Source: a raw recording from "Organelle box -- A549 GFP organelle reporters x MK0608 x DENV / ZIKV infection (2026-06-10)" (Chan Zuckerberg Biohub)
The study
Live A549 human lung adenocarcinoma cells, each well with one GFP organelle marker and one mCherry virus reporter, are filmed with or without dengue or Zika virus, and with the antiviral MK-0608 (an inhibitor of viral genome replication) or its solvent DMSO.

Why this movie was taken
It is one of 16 fields filmed with this marker under Zika virus plus 30 uM MK-0608; uninfected and DMSO wells are the comparisons. Fields of one well may overlap and are not independent replicates. Top left: GFP-TOMM20 (mitochondrial outer membrane), maximum projection that may not span the cells' depth. Top right: label-free phase, one plane. Bottom left: mCherry pAL17, a Zika translocation sensor; from general knowledge, such sensors sit in the endoplasmic reticulum and move to the nucleus when cut by the viral protease. Bottom right: merge, GFP green, mCherry magenta. Spinning-disk confocal, 0.352 µm per pixel. Four frames, 0, 6, 12 and 18 h after the first; filming began a few hours after virus was added, dose not given. Gamma 0.7, fixed contrast, bright parts can saturate; bleaching, drift and focus are uncorrected. Cells can move, divide or detach unseen between frames.

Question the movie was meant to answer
In virus-exposed cells given MK-0608, where is the sensor signal, how are the mitochondria arranged, and does either change over 18 h?

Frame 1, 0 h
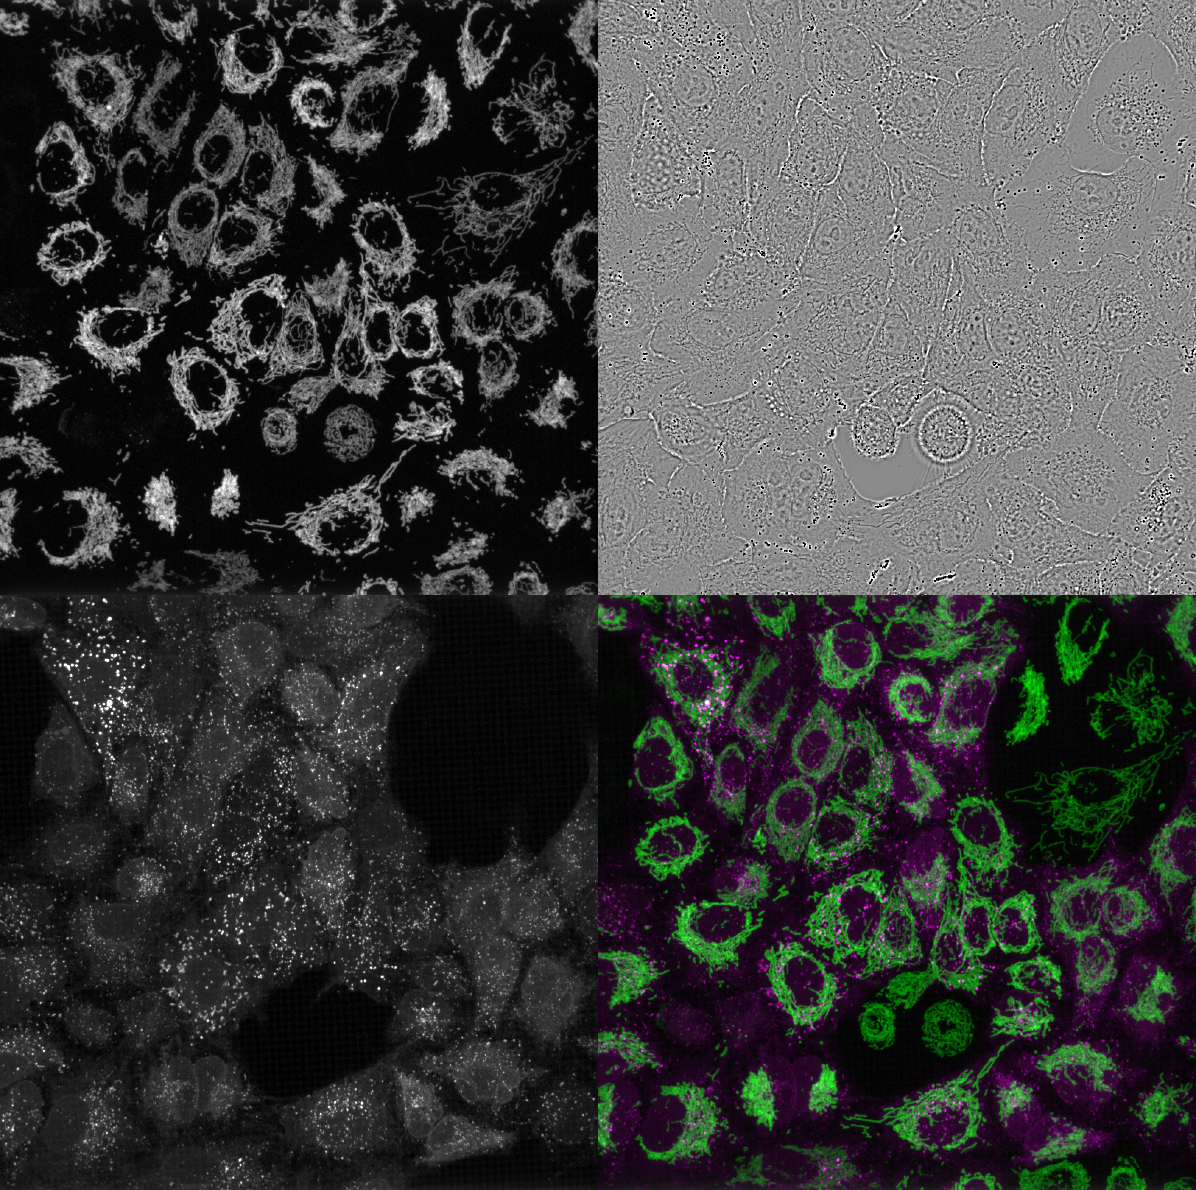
These A549 lung carcinoma cells form a nearly confluent sheet. Their mitochondria, outlined in most cells by GFP-TOMM20 in the outer membrane, constantly fuse, divide and travel along microtubules; a few sensor-positive cells carry scarcely any GFP-TOMM20, so a dark patch in that channel is not always a gap. Zika virus translates its polyprotein at the endoplasmic reticulum, where the viral protease cuts it; that protease should also cut the pAL17 sensor and send mCherry to the nucleus. MK-0608 blocks genome copying, so it should starve the cell of new protease, although incoming genomes could still be translated a little. The experiment asks whether the sensor then stays put and the mitochondria keep their form.

At this first time point most cells hold a well-connected network: tubules wrap the nucleus, and a few spread cells extend long filaments to their edges. Others pack their mitochondria into dense clumps beside the nucleus. One rounded cell, with mitochondria dispersed around a clear centre, is probably in mitosis.

The sensor varies widely between cells and is absent from several, including the rounded pair. Where expressed, it forms a faint haze plus cytoplasmic puncta, perhaps lysosomes or aggregates. Some nuclei already look as bright as their cytoplasm or slightly brighter, as they do in uninfected wells, so nuclear haze alone cannot indicate cleavage; a rise within cells would be more telling. Nothing here identifies which cells are infected.

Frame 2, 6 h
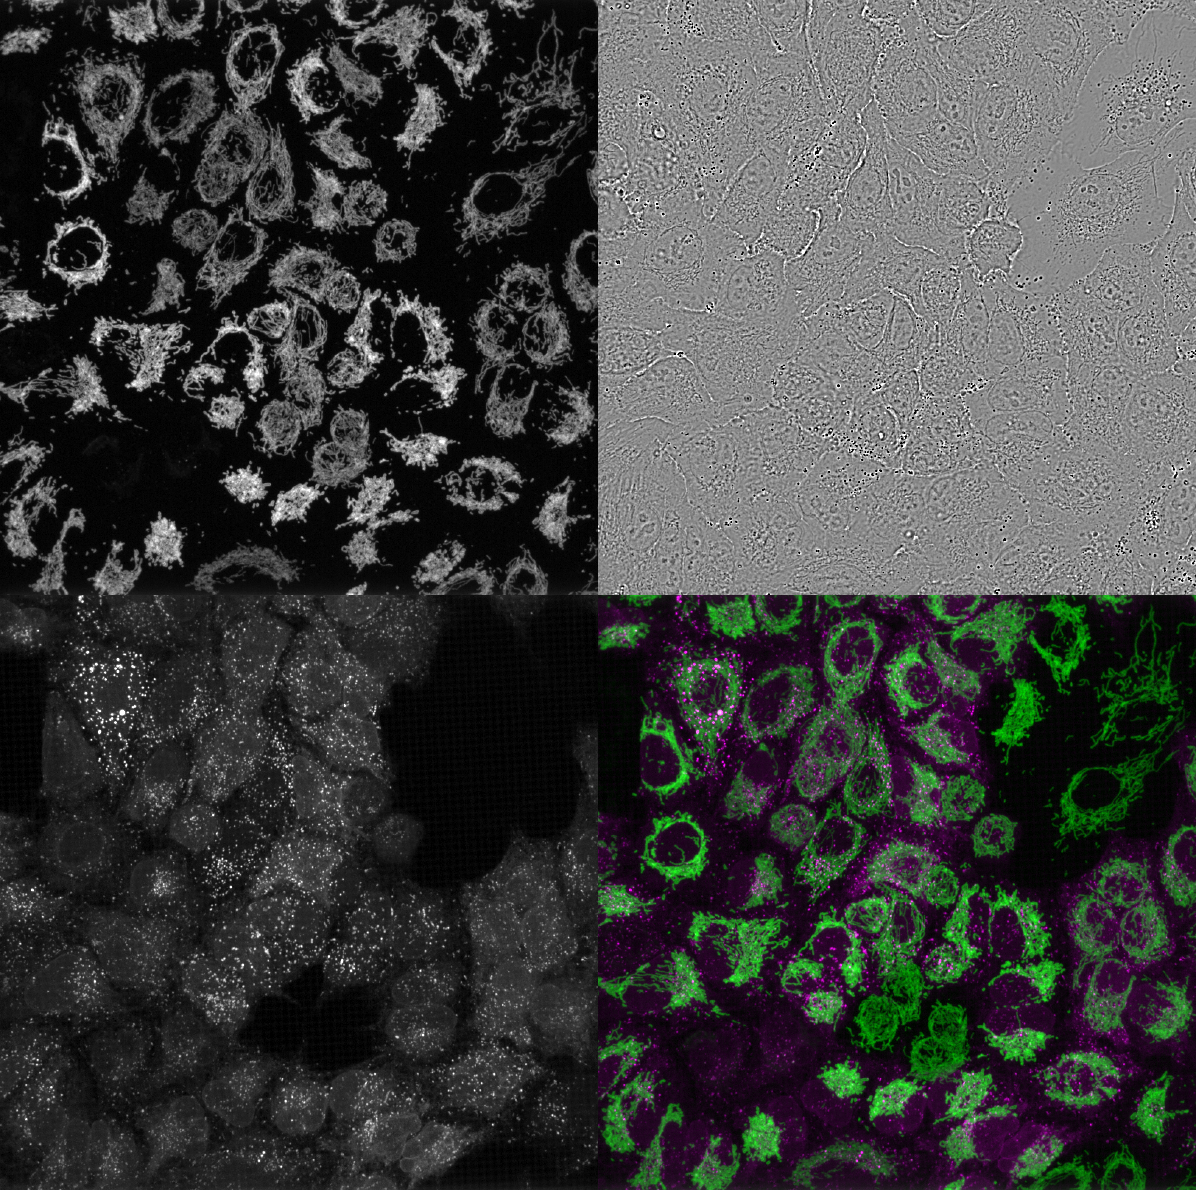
The sheet keeps growing and rearranging, with no sign of general viral damage. The clear gap beside the rounded pair has closed. Where the larger rounded cell sat, two flattened, sensor-negative cells now lie side by side, probably its daughters, which would support the mitosis reading, although the division itself was not filmed. Another cell, beside the spread sensor-negative cells, has rounded, perhaps to divide.

The sensor remains a faint haze with cytoplasmic puncta, and no nucleus stands clearly above its cytoplasm. That fits little protease activity, as expected if MK-0608 blocks replication. It is not simply too early to see cleavage: in infected wells given only solvent, several cells per field already have filled nuclei at this time. Fewer infected cells in this field would look the same, however.

Mitochondria are still mostly tubular, with no widespread fragmentation. More cells in the crowded lower sheet hold compact clumps, probably because packing leaves them less room to spread. Two spread, sensor-negative neighbours changed in opposite ways: one drew its long filaments in around the nucleus, while the other extended its network. This suggests ordinary reshaping tied to cell movement rather than a shared viral response.

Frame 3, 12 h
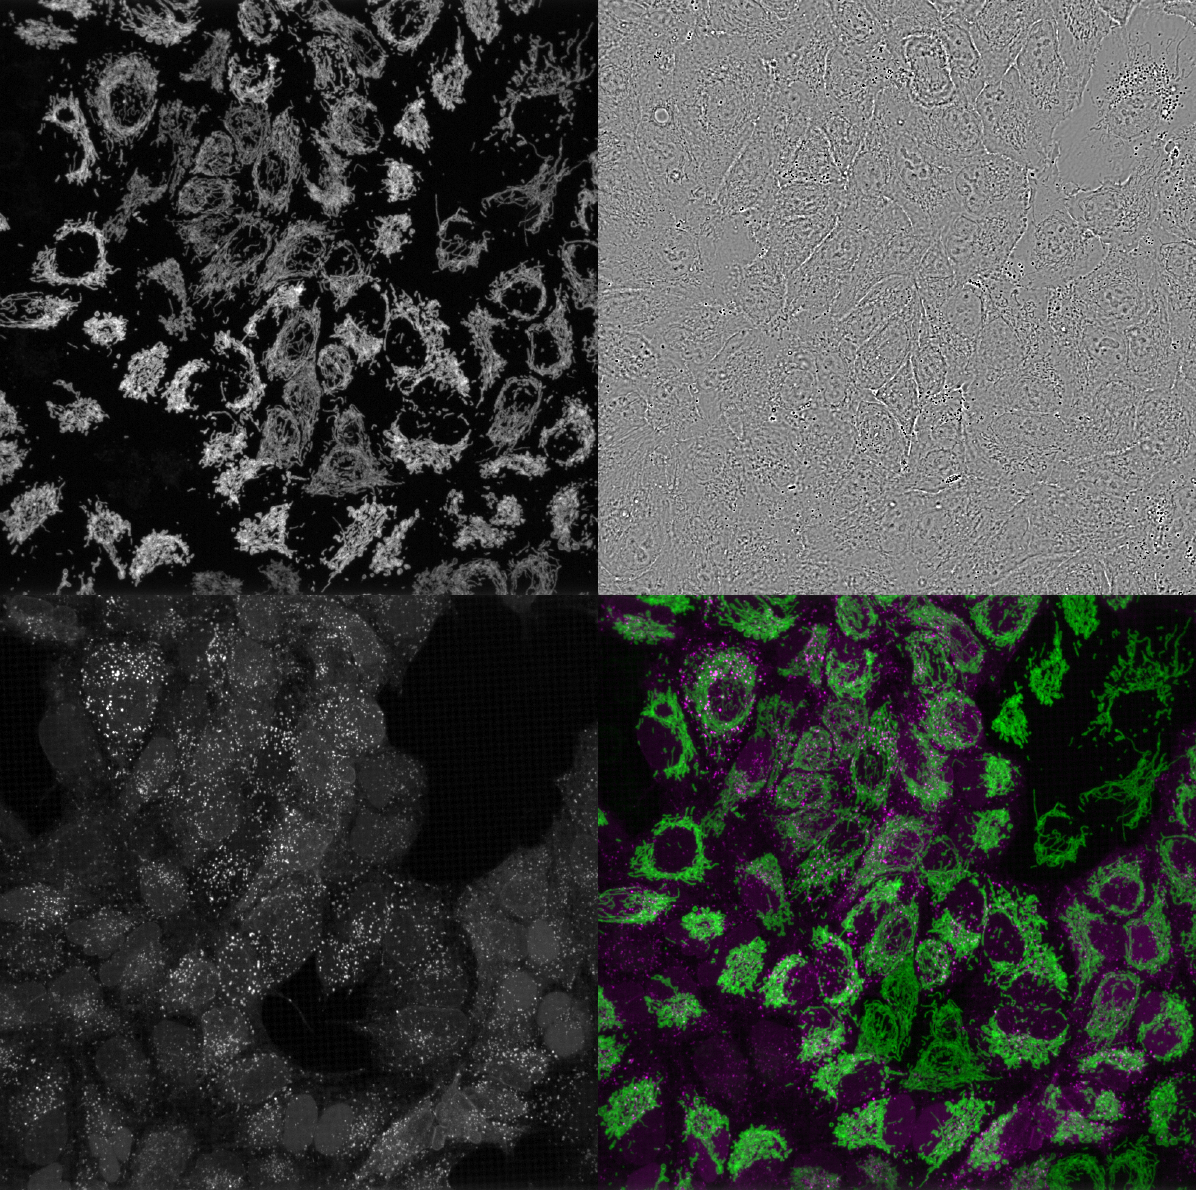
Cleaved sensor may now be starting to reach nuclei in a small subset of cells. A few nuclei, mainly toward the right and lower parts of the sheet, stand out as smooth discs slightly brighter than their cytoplasm. At this level they hardly exceed what uninfected wells show, so shape or expression could explain some of them. The contrast with infected wells given only solvent is much clearer: there, around twenty nuclei per field are already filled with mCherry. MK-0608 therefore probably holds protease production back, although these are few fields and infection is not marked.

Mitochondria do not fragment across the sheet. Some compact, sensor-expressing cells seem to hold shorter rods, a few with ring-like outlines, but overall the tubules are about as long and as thick as six hours before. The central sensor-negative cells keep fine filaments and have broadened, although the sensor-free patch they occupy has not grown.

Cells are still dividing. In the upper sheet one elongated, rounded-up cell has two dense arcs facing each other across a striated middle, the picture of anaphase or telophase, with its mitochondria drawn out alongside. The large sensor-free region is no bare space but is covered by thin, spread sensor-negative cells, and it keeps its extent; one of them has apparently given way to two smaller ones, probably daughters. The previously rounded cell beside them has flattened next to a neighbour that was already there.

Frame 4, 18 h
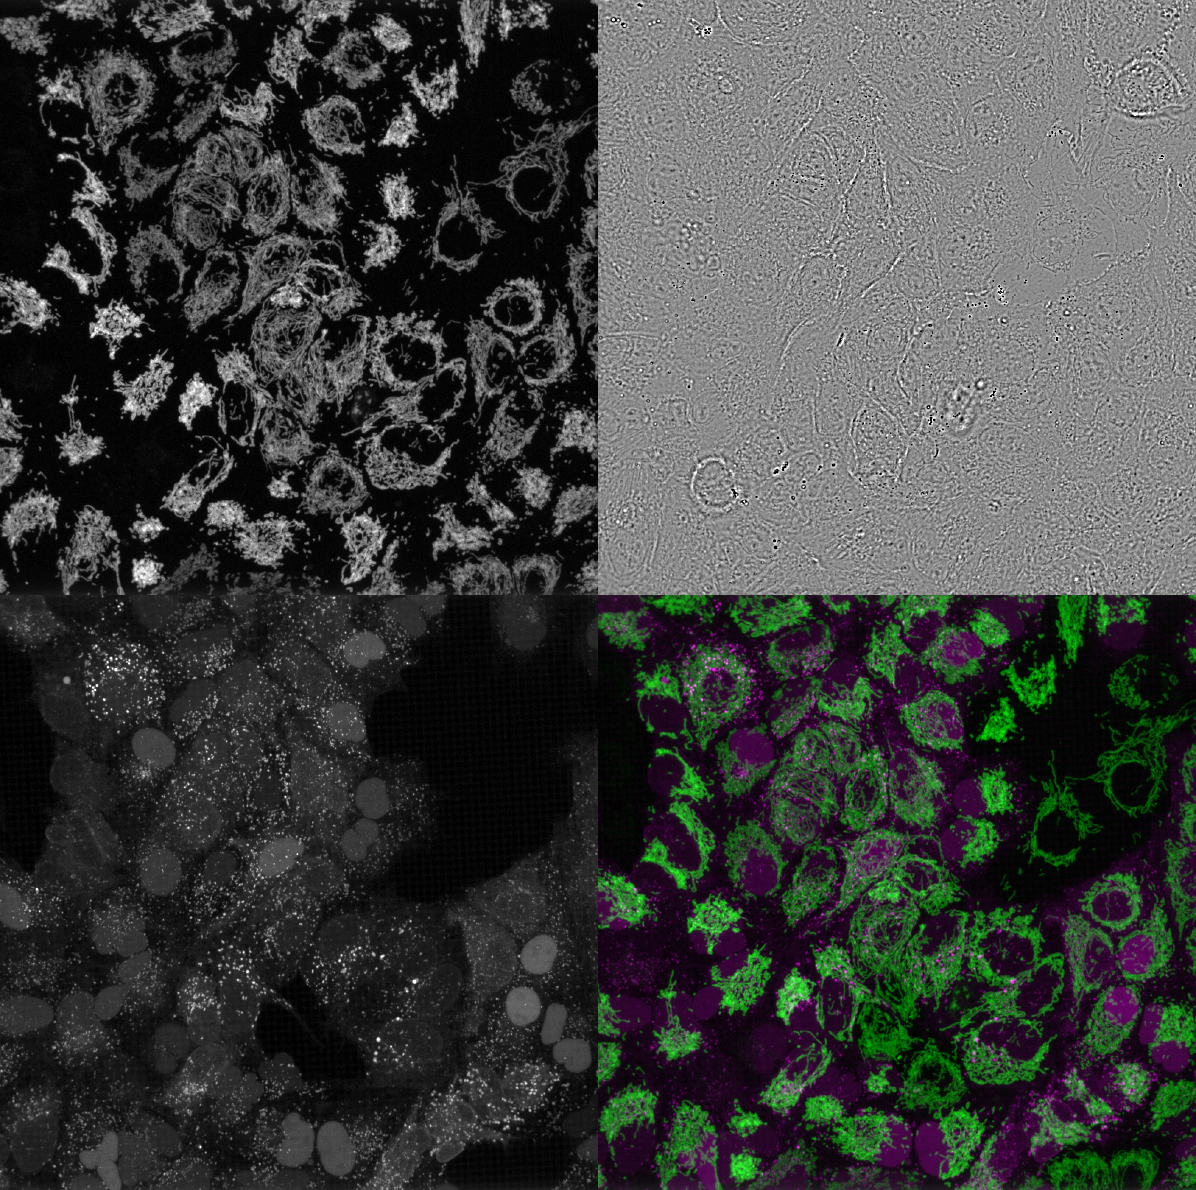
The clearest sensor change of the series came in this interval: a subset of cells, at least a dozen, now concentrates mCherry in smooth nuclei about two to four times brighter than the surrounding cytoplasm. They are scattered through the sheet, along the lower edge as well as in the upper, central and right-hand parts. This fits cleavage by the viral protease. Uninfected wells, with or without MK-0608, show no such rise over the same 18 h, so neither the drug nor time in culture explains it. Infected wells given only solvent passed this stage by 12 h and their nuclei become brighter still, so MK-0608 probably slowed the virus without stopping it. That is plausible: in Vero cells 22 µM of the drug cut Zika RNA about fifty-fold but did not abolish it [PMC4862633]. Many cells still keep haze and puncta.

Mitochondria do not follow the sensor closely. Some cells with bright nuclei have compact clumps beside the nucleus, others tubules around it, and the central cells retain dense filaments. The short-rod appearance has not become general fragmentation.

The sheet remains largely intact. One of the spread sensor-negative cells has rounded, perhaps for mitosis, and a second cell, with scarcely any TOMM20, has rounded in the lower sheet. A blebbed body with barely any TOMM20 lies close to where one of the two probable daughter cells was last seen. It is probably a dying cell or its remains, but whether it is that daughter, and why it died, cannot be told.

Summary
Zika builds its polyprotein at the ER, where the viral protease matures it. By cutting pAL17, that protease should release mCherry to the nucleus. MK-0608 should limit new protease by blocking genome copying. At 0 h these A549 cells carried mostly tubular mitochondria, with some dense clumps beside nuclei, and the sensor formed haze and puncta with some faint nuclear signal, as in uninfected wells. By 6 h a gap beside the rounded pair had closed and probable daughters had appeared, while no nucleus stood out clearly. At 12 h a few nuclei stood out slightly and one cell was caught in late mitosis. By 18 h at least a dozen nuclei, scattered through the sheet, were about two to four times brighter than their cytoplasm. Uninfected fields stayed flat, with or without the drug, and infected fields without it reached this stage by 12 h, several nuclei having filled by 6 h. The simplest reading is viral cleavage that MK-0608 delayed by roughly six hours or more but did not prevent. Juxtanuclear clumps became somewhat more common, but they were common in uninfected wells too. The sheet survived, with one probable dying cell at 18 h.

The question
The sensor is in cytoplasmic haze and puncta at 0 and 6 h, hints at nuclear gain at 12 h, and is clearly nuclear in a minority at 18 h; many cells keep puncta. Mitochondria begin as perinuclear networks with some clumps, and tubules persist to 18 h without general fragmentation or shortening. Mitochondrial form does not track nuclear sensor consistently. Comparison fields make a viral cause for the nuclear gain likely and show a drug effect on its timing. In one infected solvent field measured, mitochondria became shorter and more fragmented, but an uninfected solvent field shortened too, so mitochondrial shape is not a clean sign of virus here. The movie cannot show which cells are infected, and a handful of fields, from one well per condition, cannot say how well MK-0608 worked. Six-hour gaps prevent secure tracking.

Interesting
1. Bright nuclei at 18 h include neighbouring groups, notably at the right, and a close pair at the lower edge already faintly visible at 12 h. Two adjacent cells beside the spread sensor-negative cells, one of them rounded at 6 h, also brighten together. Sister cells may share infection or sensor level, or virus may spread locally. Low confidence. Frequent imaging with lineage tracking, then viral-RNA or NS3 staining, would test this.

2. A cell with unusually bright, large puncta apparently keeps them throughout, without obvious nuclear gain. Similar cells occur in an uninfected well, so the puncta do not need virus. Because red fluorescent proteins of this kind can resist lysosomal breakdown and accumulate there [PMC9385206], these may be lysosomal stores rather than available sensor. The persistence is fairly clear; the identity is a guess. LAMP1 co-staining and bafilomycin would test it.

3. Mitochondrial clumps occupy one side of some nuclei, including a sensor-negative cell at 0 h, and they are just as evident in uninfected wells. Clumping therefore requires neither the sensor nor infection, and may reflect crowding or microtubule-based transport. Moderate confidence in the pattern, low in the cause. Plating at different densities, with tubulin staining, would separate these.

